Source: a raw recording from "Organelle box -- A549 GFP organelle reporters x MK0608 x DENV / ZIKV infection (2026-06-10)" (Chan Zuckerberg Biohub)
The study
Live A549 human lung adenocarcinoma cells, each well carrying one GFP organelle marker and one mCherry virus reporter, are imaged with or without dengue or Zika virus, and with MK-0608 (an inhibitor of viral genome replication) or its solvent DMSO, to follow organelles and infection together.

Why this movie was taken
It is one field of an uninfected, DMSO-only control well (012), for comparison with MK-0608 and Zika-infected wells. No virus or drug was given. Top left: GFP-SEC61B (endoplasmic reticulum marker). Top right: label-free phase, one plane. Bottom left: mCherry pAL17, a ZIKV translocation sensor; from general knowledge, not the record, such sensors are anchored in the endoplasmic reticulum and move into the nucleus once cut by the viral protease. Bottom right: merge, GFP green, mCherry magenta. Spinning-disk confocal, 0.352 µm per pixel. Only 4 frames, at 0, 6, 12 and 18 h after the first, so cells can move, divide or detach unseen between frames. GFP is a maximum projection that may not span the whole cell depth. Contrast is fixed, gamma 0.7; the brightest parts can saturate. Bleaching, drift and focus are uncorrected. The field was not chosen for what it shows.

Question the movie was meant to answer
Without virus or drug, how do the cells, the SEC61B signal and the pAL17 signal look, and does anything change over 18 h?

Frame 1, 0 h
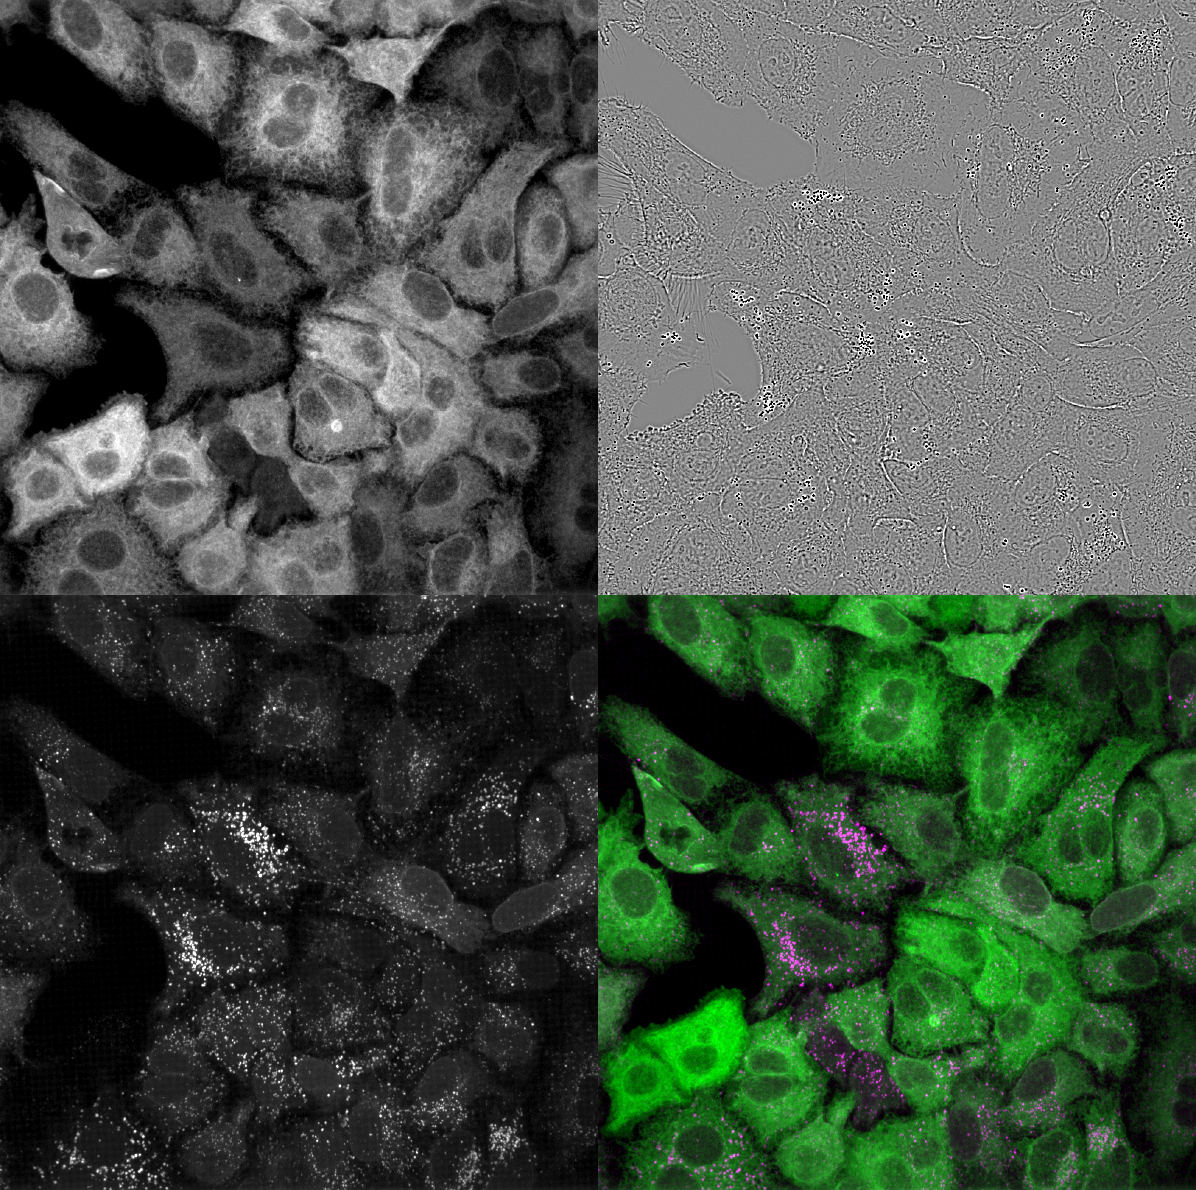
These A549 lung epithelial cells form a nearly confluent, proliferating sheet with two gaps, and they show what the ER and the sensor look like without virus or drug. In phase, thin cell edges that contain almost no ER already cover more than half of the lower gap. SEC61B belongs to the ER's protein-translocation channel, so GFP-SEC61B marks the membrane where secretory and membrane proteins are made. Flaviviruses replicate on this membrane, and the ZIKV protease would cut pAL17 free to enter the nucleus. With no protease here, any nuclear sensor signal sets the background for the infected wells.

One wedge-shaped cell between the gaps is very probably in early mitosis. It has no smooth nuclear outline, only a compact, irregular area that excludes both markers, as condensed chromosomes would, and its ER is packed into bright plates at the cell edge. In other human cells, ER sheets also move to the periphery on entering mitosis [PMC13337110].

Elsewhere the ER surrounds the nuclei, continues into the nuclear envelope and thins into a lacy network. SEC61B brightness differs widely between neighbours, most likely with expression. Several cells appear binucleate, and one contains a compact SEC61B-bright body of unknown nature.

Over a faint diffuse pAL17 signal, most cells carry puncta, densely clustered beside the nucleus in two of them. These are probably lysosomes, where mCherry stays fluorescent [PMC3931630], though aggregates or autofluorescence are possible. Two neighbouring nuclei are brighter than most, but their own cytoplasm is at least as bright, so these cells simply hold more sensor.

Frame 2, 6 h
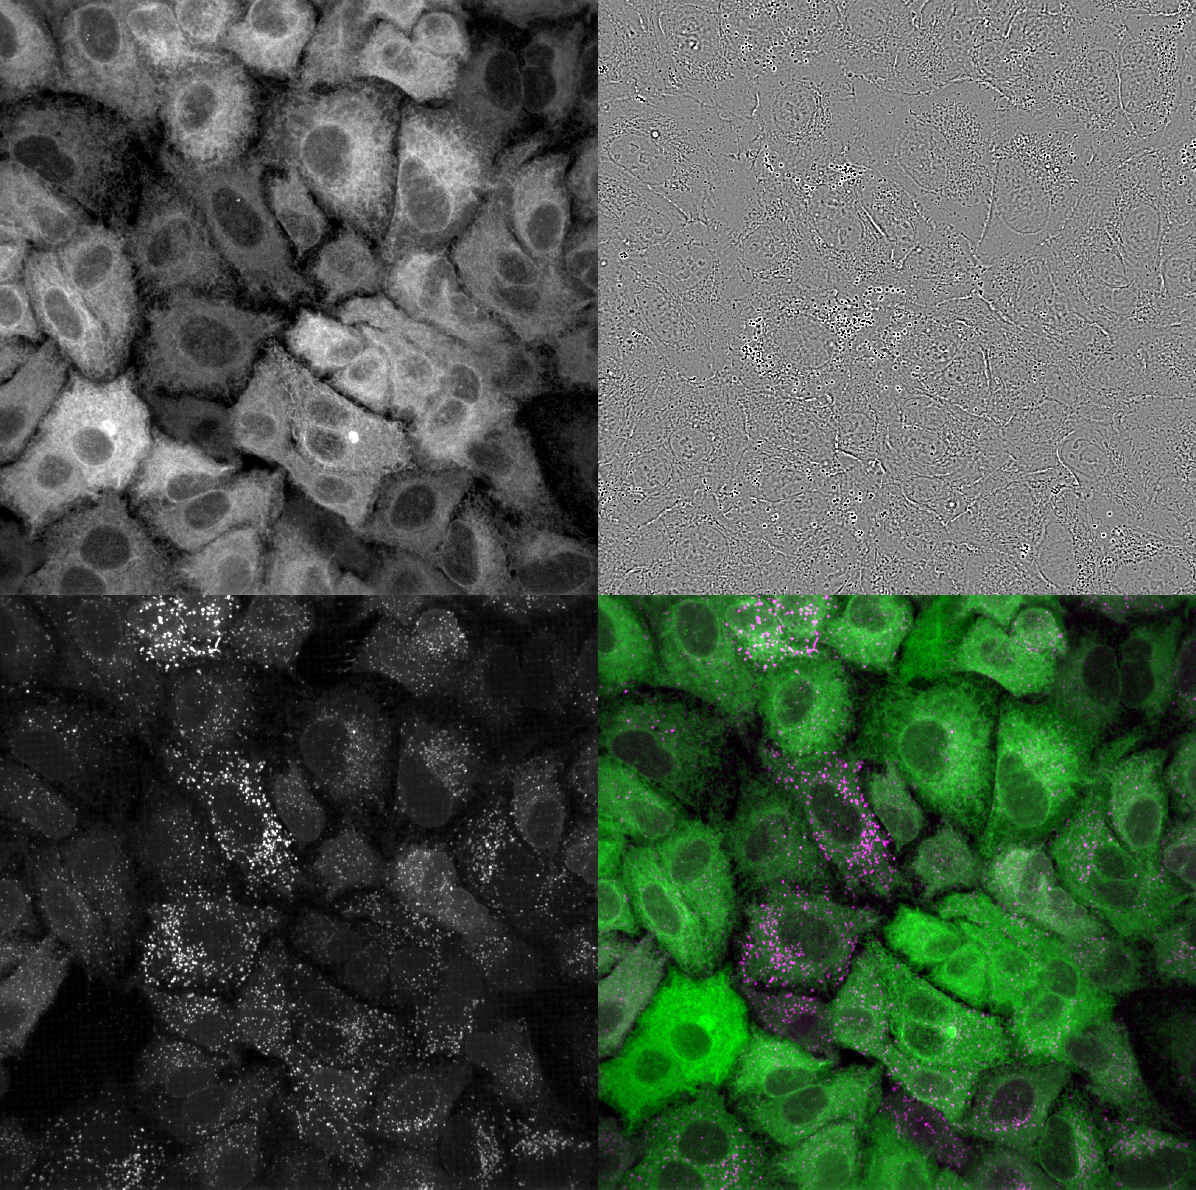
Without virus or drug, the A549 sheet has closed on itself. Both gaps are now occupied, one partly by a broad, thin cell with faint SEC61B. Spreading and crawling probably did most of this, but division may have contributed: where the mitotic cell lay at 0 h, every nucleus now has a complete envelope, so it has probably finished dividing. A closely paired set of cells reaching into the lower gap could include its daughters, though they could also be neighbours that moved in. The puncta-rich cell that bordered this gap has lost its tapered extension and become polygonal, as expected once neighbours surround it.

The ER remains reticular, and the compact SEC61B-bright body persists in what looks like the same binucleate cell, so it is stable over hours. The cell brightest for SEC61B now also has a bright patch beside its nucleus, where only a small, ring-like structure was seen before.

pAL17 shows no general move into nuclei. Both puncta-rich cells keep their load, but the puncta are somewhat less tightly clustered, consistent with mobile vesicles such as lysosomes. A third such cell at the field edge probably migrated in. The cell brightest for SEC61B has almost no pAL17, while a neighbour entering the former gap has a strong diffuse signal, so the two markers vary independently. Where the brighter nuclei lay at 0 h, sensor-rich nuclei are still present but cannot be matched with confidence.

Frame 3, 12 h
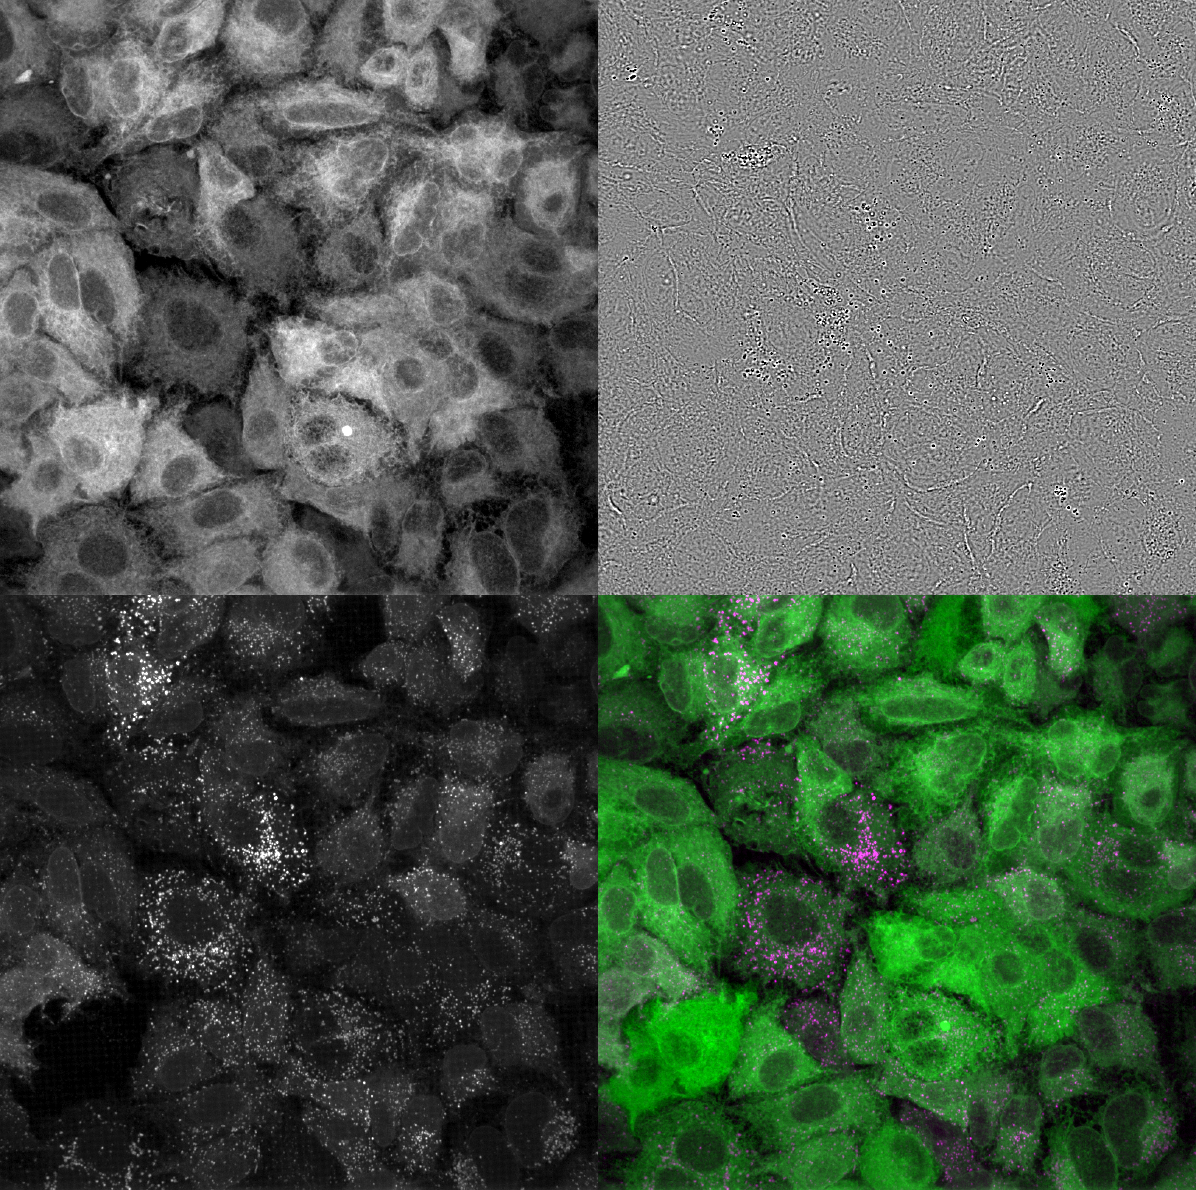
The A549 sheet keeps rearranging and is becoming more crowded, with cells dividing as well as moving. Where two broad cells lay side by side, several smaller or elongated ones now sit, one with a narrow, stretched nucleus. Two small, adjacent cells near the upper edge, with small nuclei and bright encircling ER, could be recent daughters.

One large, dim cell is probably in mitosis now. It has no nuclear envelope; its ER fills the cell almost evenly, with short bright strands and dark, membrane-free patches near the centre. ER strands around a spindle and chromosomes would look like this, and a mitotic-looking cell elsewhere in this well has a similar pattern. Stress or an overlapping cell is less likely but cannot be excluded without a DNA marker.

Elsewhere the ER stays lacy and continuous with the nuclear envelopes. The binucleate cell with the SEC61B-bright body is now rounder with a spiky ER margin, probably because its contacts have changed; the body persists, while the bright patch in the SEC61B-brightest cell is gone.

pAL17 still shows no strong nuclear shift. In the two tracked puncta-rich cells, the puncta gather beside the nucleus in the upper one and spread around it in the lower. Such reorganisation favours mobile vesicles, probably lysosomes, over fixed aggregates. The third has moved further into view, supporting migration. The neighbour rich in diffuse pAL17 has spread a broad, ragged edge along the former gap, so its brightness there reflects a cell moving in, not sensor activation.

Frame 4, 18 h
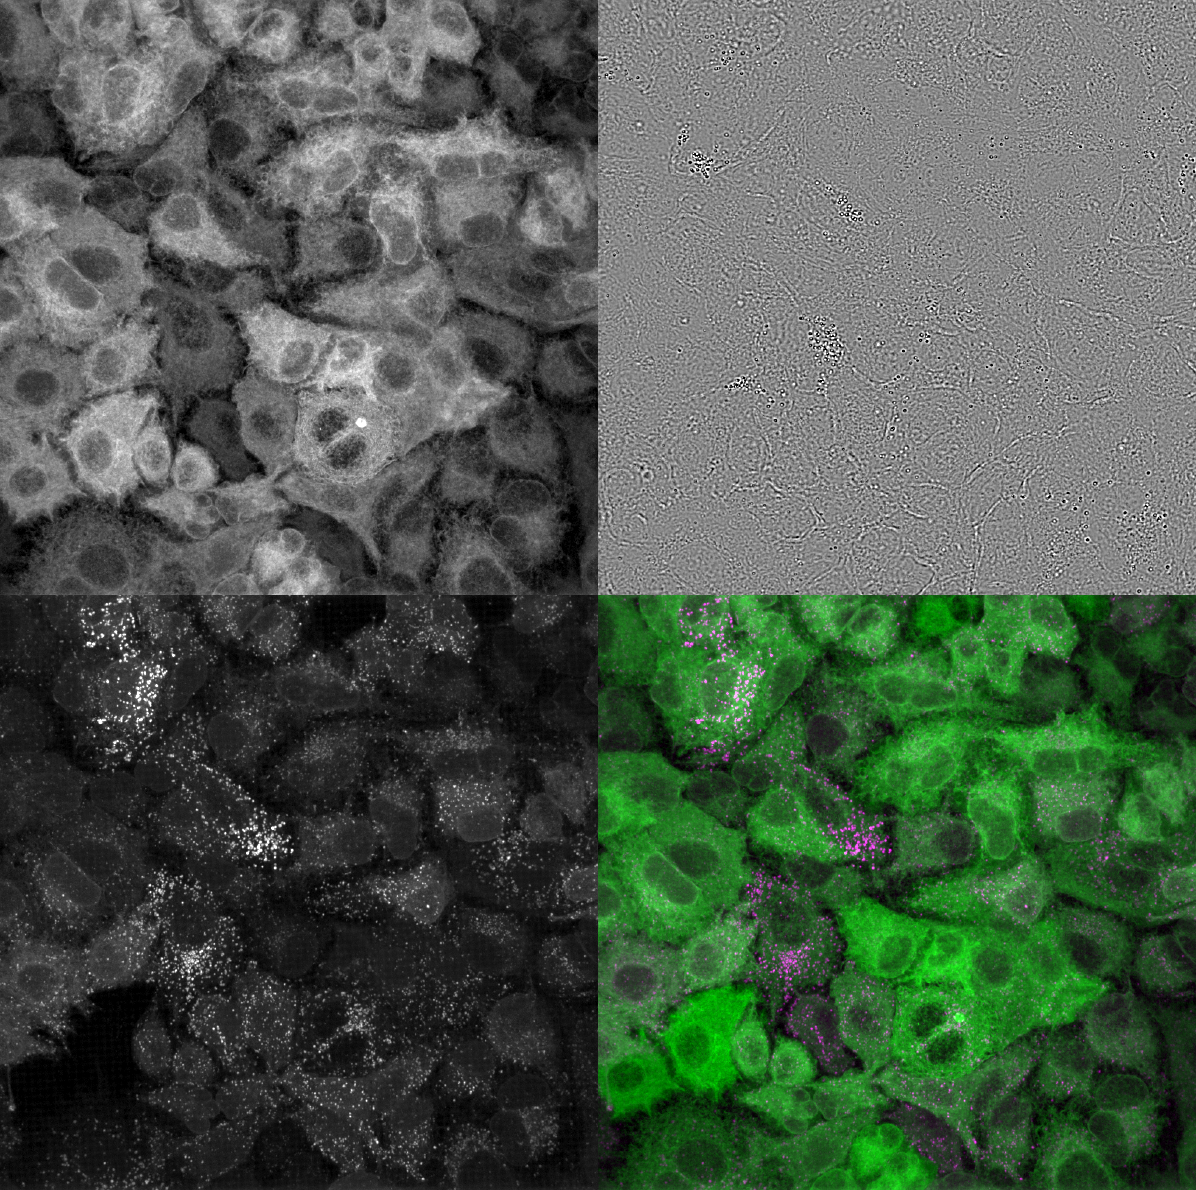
The uninfected sheet stays confluent and has grown denser: about 72 nuclei can be picked out by eye, against about 50 at 0 h, more than closing the small gaps would give. Division is the likely main source, with some cells moving in. Beside the cell that was brightest for SEC61B at 0 h, two small, rounded cells now occupy the place of one larger cell. They are most likely its daughters, although mitosis itself fell between frames; unlike the bright cell, they carry pAL17. Where the dim cell lacked a nuclear envelope at 12 h, two dim nuclei with distinct envelopes now lie close together. This fits mitosis followed by envelope reassembly, but neighbours moving in could look the same.

The ER elsewhere remains lacy, and the binucleate cell keeps its SEC61B-bright body. The formerly brightest cell has dimmed by roughly a third while the sheet as a whole has not, so simple bleaching is unlikely; expression, shape or focus could explain it. Near the lower edge, a rounded, pAL17-poor cell with one clear nucleus at 12 h has been replaced by a compact, lobed one with several rounded compartments. Another cell nearby also shows several small, nucleus-like rings. Abnormal division, overlap or, for the compact cell, early death could explain them.

pAL17 puncta in the lower puncta-rich cell have mostly regrouped from a ring into a cluster beside the nucleus, as expected of mobile, probably lysosomal, vesicles. No strong nuclear shift occurs, so over 18 h this control shows cell turnover and movement but no infection-like sensor response.

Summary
A549 cells form a migrating, proliferating epithelial sheet. Their ER makes secretory and membrane proteins, and SEC61B marks its translocation channel. At 0 h the sheet had two gaps, one already partly covered by thin cell edges; by 6 h both were occupied. Visible nuclei rose from about 50 to about 72 over 18 h (counted by eye). Two cells were probably caught in mitosis, one beside the gaps at 0 h and one at 12 h: neither had a nuclear envelope, and in both the ER was reorganised around membrane-free areas. At 18 h two close dim nuclei lay where the second had been, and two small rounded cells elsewhere were probably daughters. Other cells mostly kept a lacy ER continuous with clear nuclear envelopes; exceptions at 18 h were a compact, lobed cell and another with several small nuclear rings.

The ZIKV protease should release pAL17 from the ER into the nucleus. With no virus, its diffuse signal was faint in most cells and stronger in a few, and in the sensor-rich cells measured their nuclei did not clearly outshine their own cytoplasm. Its bright puncta, probably lysosomal, spread out and regrouped between frames without a lasting trend.

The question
Largely answered for the baseline. All four frames show a reticular ER whose SEC61B brightness varies widely between cells, and pAL17 as diffuse signal plus puncta. What changes is the sheet (gap closure, division, crowding) and the position of puncta. There was no general ER remodelling outside probable mitoses and no strong pAL17 shift into nuclei. On the same display scale, two Zika-infected DMSO fields from one well gain many evenly bright nuclei by 12 h, their cytoplasm emptied of diffuse sensor by 18 h; at 18 h, six such nuclei in one of them read 48–72 units, against at most about 33 in the nuclei measured here. The field median of pAL17 rose by about 30% over 18 h, but by about 50% in another field of this well, while the sheet grew denser, so this slow rise is not a sign of infection. The movie cannot separate DMSO effects from normal behaviour or reveal events between frames, and small trends need correction for bleaching, focus and cell density.

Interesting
1. The binucleate cell's compact SEC61B-bright body, about 3 µm across, lasts from 0 to 18 h, and pAL17 puncta are about twice as dense around it as farther out at every time. It could be stacked ER caused by GFP-SEC61B overexpression, or an aggregate. One Zika-infected field shows large SEC61B-bright masses beside many nuclei at 18 h, so one compact bright body alone cannot indicate infection. Its persistence is clear, its identity uncertain. Electron microscopy of the same cell and photobleaching recovery would test this.

2. A few cells carry far more pAL17 puncta than their neighbours. The two tracked ones are dim for SEC61B, and the cell brightest for it at 0 h has almost no pAL17, but the third puncta-rich cell is not dim. Expression or degradation may differ between cells. I am confident of the heterogeneity but not of an inverse relation. LAMP1 staining, a lysosome inhibitor, sensor-free cells and single-cell measurements would help.

3. The compact, lobed cell at 18 h encloses several rounded compartments, possibly nuclear fragments after failed mitosis, overlapping daughters or early death. A nearby cell with several small nuclear rings makes abnormal division plausible in this line. Confidence is low. A DNA dye, a caspase reporter and imaging every 10 minutes would distinguish them.

